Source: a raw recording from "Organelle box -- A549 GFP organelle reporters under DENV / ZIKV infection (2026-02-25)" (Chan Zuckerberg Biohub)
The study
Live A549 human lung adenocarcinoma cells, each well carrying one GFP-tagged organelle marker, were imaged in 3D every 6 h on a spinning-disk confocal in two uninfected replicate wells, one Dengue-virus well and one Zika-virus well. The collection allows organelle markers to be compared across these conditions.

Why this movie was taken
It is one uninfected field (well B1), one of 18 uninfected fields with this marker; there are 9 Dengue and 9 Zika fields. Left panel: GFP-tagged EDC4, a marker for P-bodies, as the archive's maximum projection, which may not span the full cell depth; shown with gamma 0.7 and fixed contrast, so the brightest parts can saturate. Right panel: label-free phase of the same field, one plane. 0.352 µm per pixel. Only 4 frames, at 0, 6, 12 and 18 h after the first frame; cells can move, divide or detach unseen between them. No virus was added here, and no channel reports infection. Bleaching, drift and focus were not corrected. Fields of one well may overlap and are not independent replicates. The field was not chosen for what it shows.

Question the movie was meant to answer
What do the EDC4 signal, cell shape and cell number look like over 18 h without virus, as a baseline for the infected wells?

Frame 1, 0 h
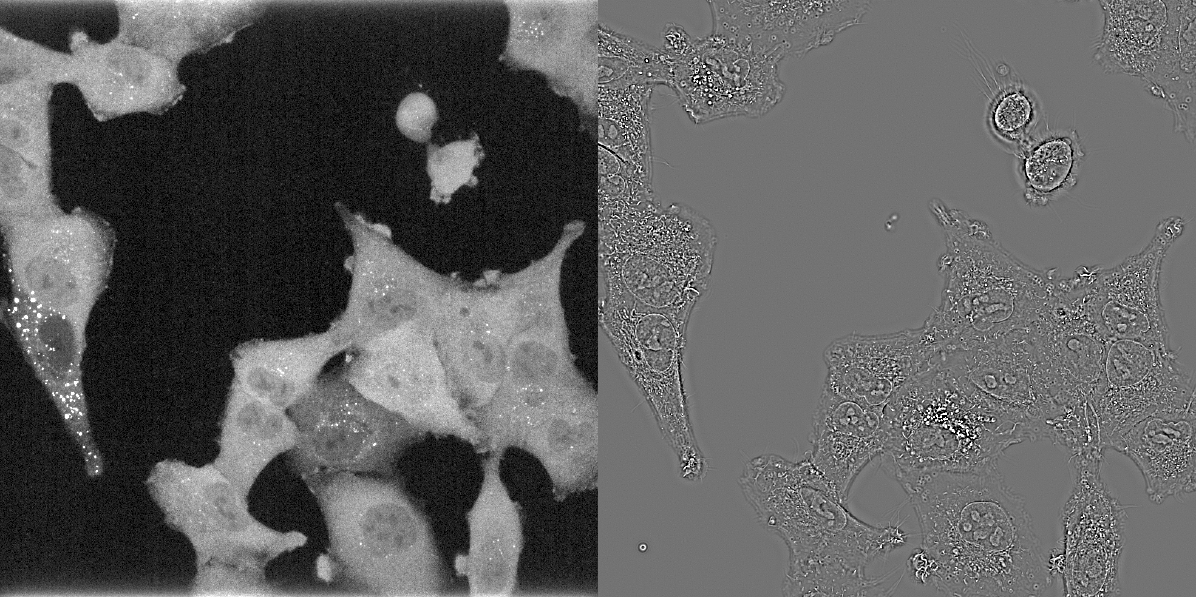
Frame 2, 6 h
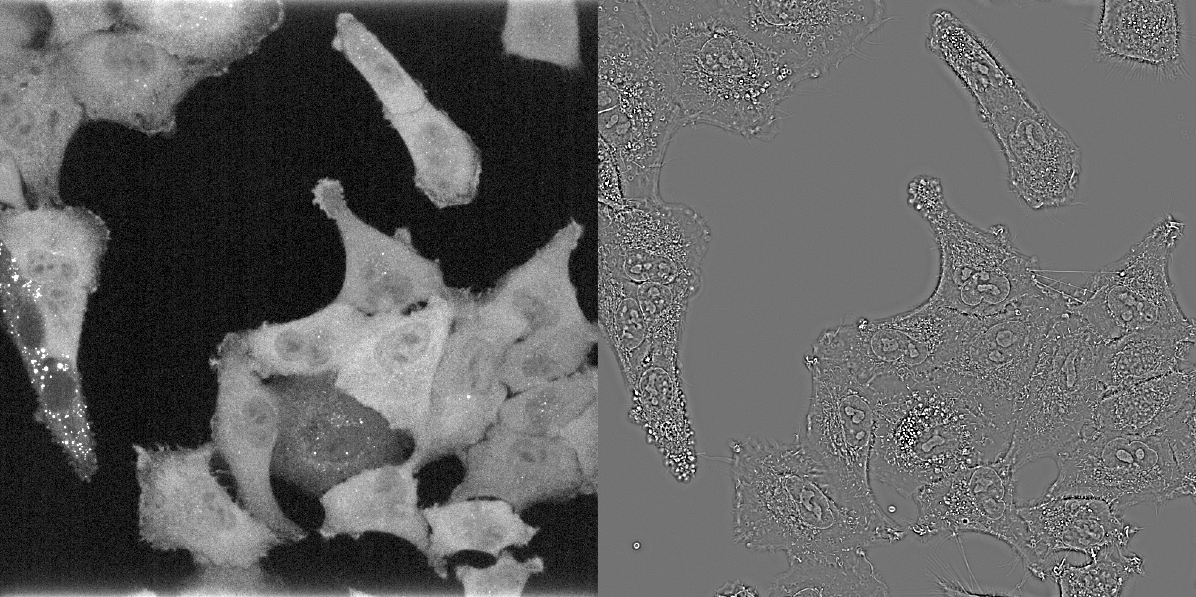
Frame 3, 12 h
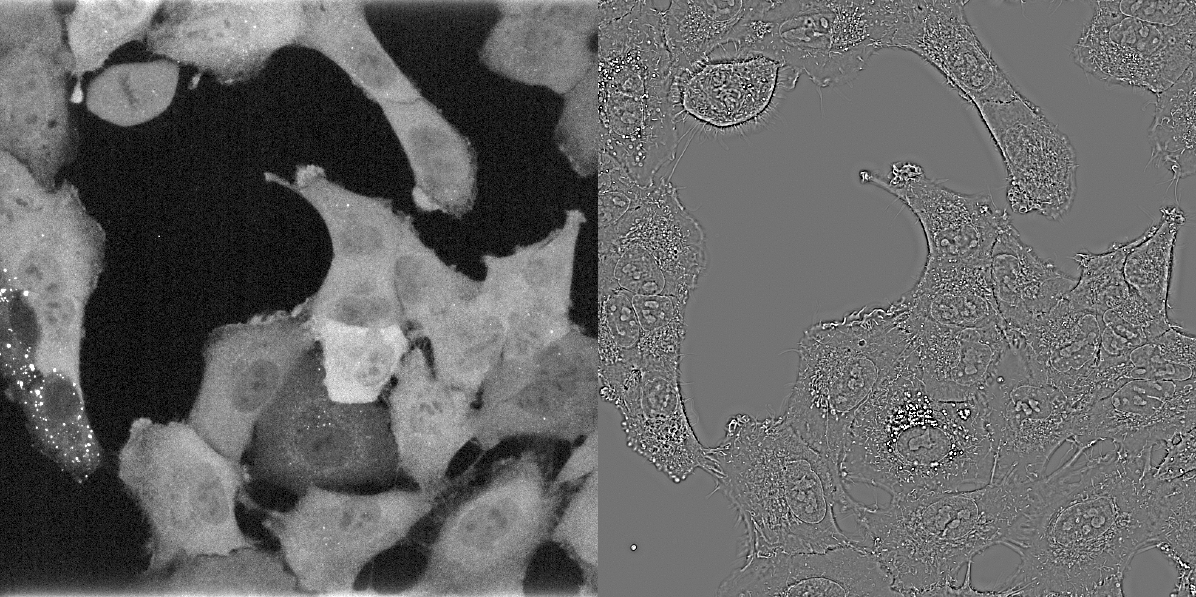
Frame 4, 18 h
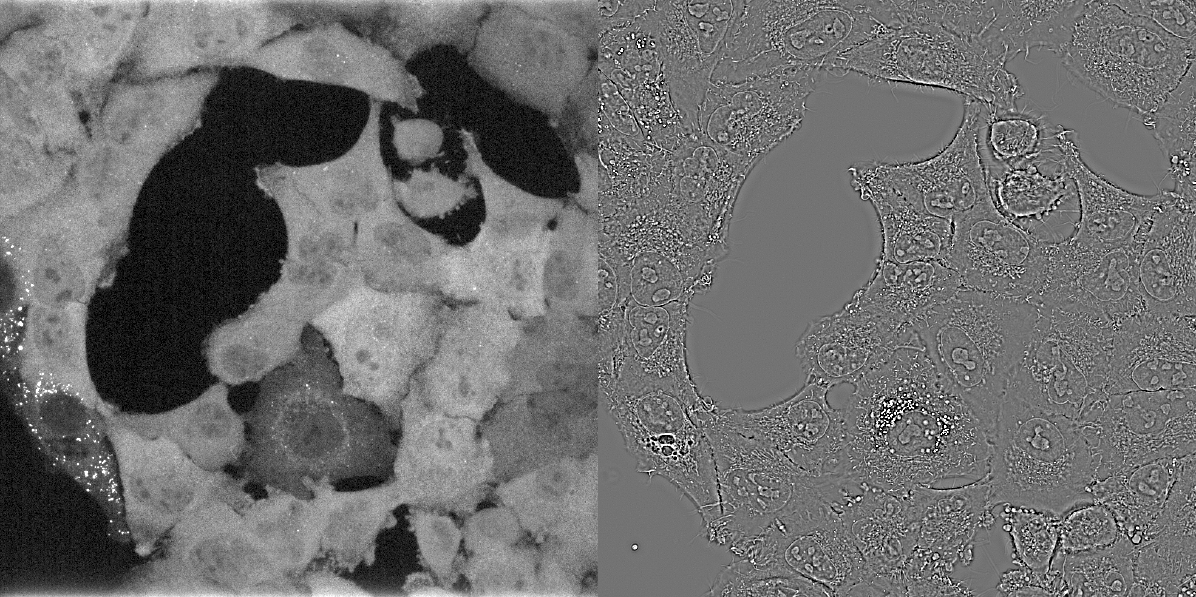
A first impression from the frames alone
A minority EDC4 state with many large foci and a depleted cytosol lasts 18 h without virus. Seen: dozens of large bright EDC4 foci sit in a dim cytoplasm at all four times, while puncta fade in ordinary cells. Known: P-bodies are normally dynamic and exchange protein with the cytosol. Inference: EDC4 in these cells may be held in a stable condensate or aggregate, or another P-body component or RNA load may have shifted the balance. This could be mistaken for a virus effect in infected wells.

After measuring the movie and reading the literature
Rare dim uninfected cells keep bright EDC4 foci
In two fields of one uninfected well, one or two dim cells per field keep dozens of bright spots of the P-body marker EDC4 for 18 hours while spots fade in the other cells; the cause is untested, and a mixed tagged population explains it at least as well as a locked-up protein aggregate.

What cannot be settled comes first. Whether these foci exchange protein, contain other P-body proteins, or reflect a different tagged allele was not tested and cannot be from these images.

P-bodies are cytoplasmic granules of RNA and decay proteins; EDC4 is one of their scaffolds. What is seen is a focus-rich, dim cell type in 2 of 6 movies, one or two cells each, both in uninfected well B1. The main cell has 58, 51, 45 and 52 foci over 18 h, and its cytosol is 0.35-0.43 times that of its neighbour. In the same two fields, ordinary cells had 1-11 foci at 0 h and 0-4 at 18 h in a common window, leaving aside two windows that touch the focus-rich cell; focus-rich cells had 19-27. Ordinary foci fell about sixfold per area in the main field with little loss of diffuse signal, while strong foci in the focus-rich cells stayed at 21-22.

Part of the original claim fails. The foci are no wider than those of ordinary cells, about 0.6 µm, under two pixels. They look large because they are bright and clipped.

Could processing have made this? Projection stacks foci from all depths, so it can inflate number and focus share, and thin cells look dimmer. But touching cells share the same projection, contrast and focus, and differ greatly, so processing alone is unlikely. Clipping hides the true focus brightness.

'Depleted' implies that EDC4 moved into the foci. Fits place about 24-41% of the missing signal there, measured against one neighbour and uncertain because of clipping. I infer that these cells also contain less diffuse reporter, in a mixed tagged population. Three results go against making that the whole story: the nuclear/cytosol ratio overlaps with ordinary cells by outline; an equally dim central cell lost its foci; and the tagging method is unknown. Raised P-body assembly remains a serious rival. A stable aggregate is not shown: the state lasts, but no single focus was followed. Autofluorescence is unlikely, on weak phase evidence; another marker line is not excluded.

The record does not mention it. The nearest paper opened, PMC3534667, reports variable P-body numbers, typically 3-9 per cell, and no memory across mitosis. A daily oscillation of EDC4 foci might explain the ordinary fade. What is left as new is a lasting focus-rich minority, counted in one well only.

Practical point: such a cell in an infected well could be mistaken for a virus effect. Decisive tests are DCP1A/DDX6 and total-EDC4 staining, FRAP, genotyping of sorted cells, and a count over all 18 fields.

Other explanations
1. Raised, persistent P-body assembly with true sequestration (about 0.27). For: strong-focus count constant while 19-20 other cells per time point have few; 19-36% of in-outline signal in foci even with clipping; explains what the preferred reading cannot, point (b). Against: foci explain only about a quarter to two fifths of the dimness.
2. Stable EDC4-GFP aggregate, the first reader's idea (about 0.1). For: the state lasts 18 h. Against: foci are no wider than ordinary ones and change position between frames; no single focus was followed and exchange was not measured.
3. Autofluorescent lysosomes or lipid (0.05). Against: no enrichment of phase granules at foci (9-15 against 10-17 at random; weak, as phase is one plane and GFP a projection); the most granular cell has weak spots. For: spots in a GFP-dark cell reach 158-191, so some cellular spots need no strong reporter.
4. Contamination by another marker line (0.05). For: one well. Against: no Golgi ribbon; nucleus not bright as LC3 often is. Open.
5. Projection, display or focus alone (0.03). See report.
6. Stress: the lower main cell is blebbed at 6-12 h and vacuolated at 18 h; the B1_4 cells look healthy. Possible contributor.

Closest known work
Nearest, opened: PMC3534667 (passages). GFP-Dcp1a live in U2OS: P-bodies vary in number, typically 3-9 per mammalian cell, dissolve at mitosis, and show no memory between mother and daughters. Same: live P-body marker over 14-15 h. Differs: other protein and cell line; no focus-rich minority in the passages read. Left as new: a few A549 cells with 38-67 EDC4 foci lasting 18 h while others fade.
PMC6828937 (passages): EDC4 and DDX6 foci oscillate with a near-24 h period in synchronised Neuro2A (2.3-7.9 EDC4 foci per cell). A possible cause of the fade in ordinary cells; fixed cells, no persistent minority.
PMC13615683 (passages): DYRK1B activity raises P-body abundance; a possible route, untested here.
PMC9987799 (passages): NLS-EDC4 forms nuclear dots; co-expressed NBDY makes it diffuse in 59% of co-expressing cells, so partners shift assembly. Transfected nuclear constructs.
PMC11037917 and PMC13300116: search results only, not opened.

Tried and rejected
'Large foci': tested by clip-aware fits in focus-rich and ordinary cells, not supported. Overlap of the two B1 fields: correlation peaks gave different small corner offsets at 0 and 18 h and the content there does not match by eye; the formal peak at 0 h was not negligible (8.5 SD, small overlap), so separateness of the cells rests on the visual check. Image-wide spot counts include edge and background peaks and were dropped. Phase granules as source: no enrichment. Frequency in all 18 fields: not countable (5-movie limit). Search for flavivirus effects on P-bodies: quota spent.

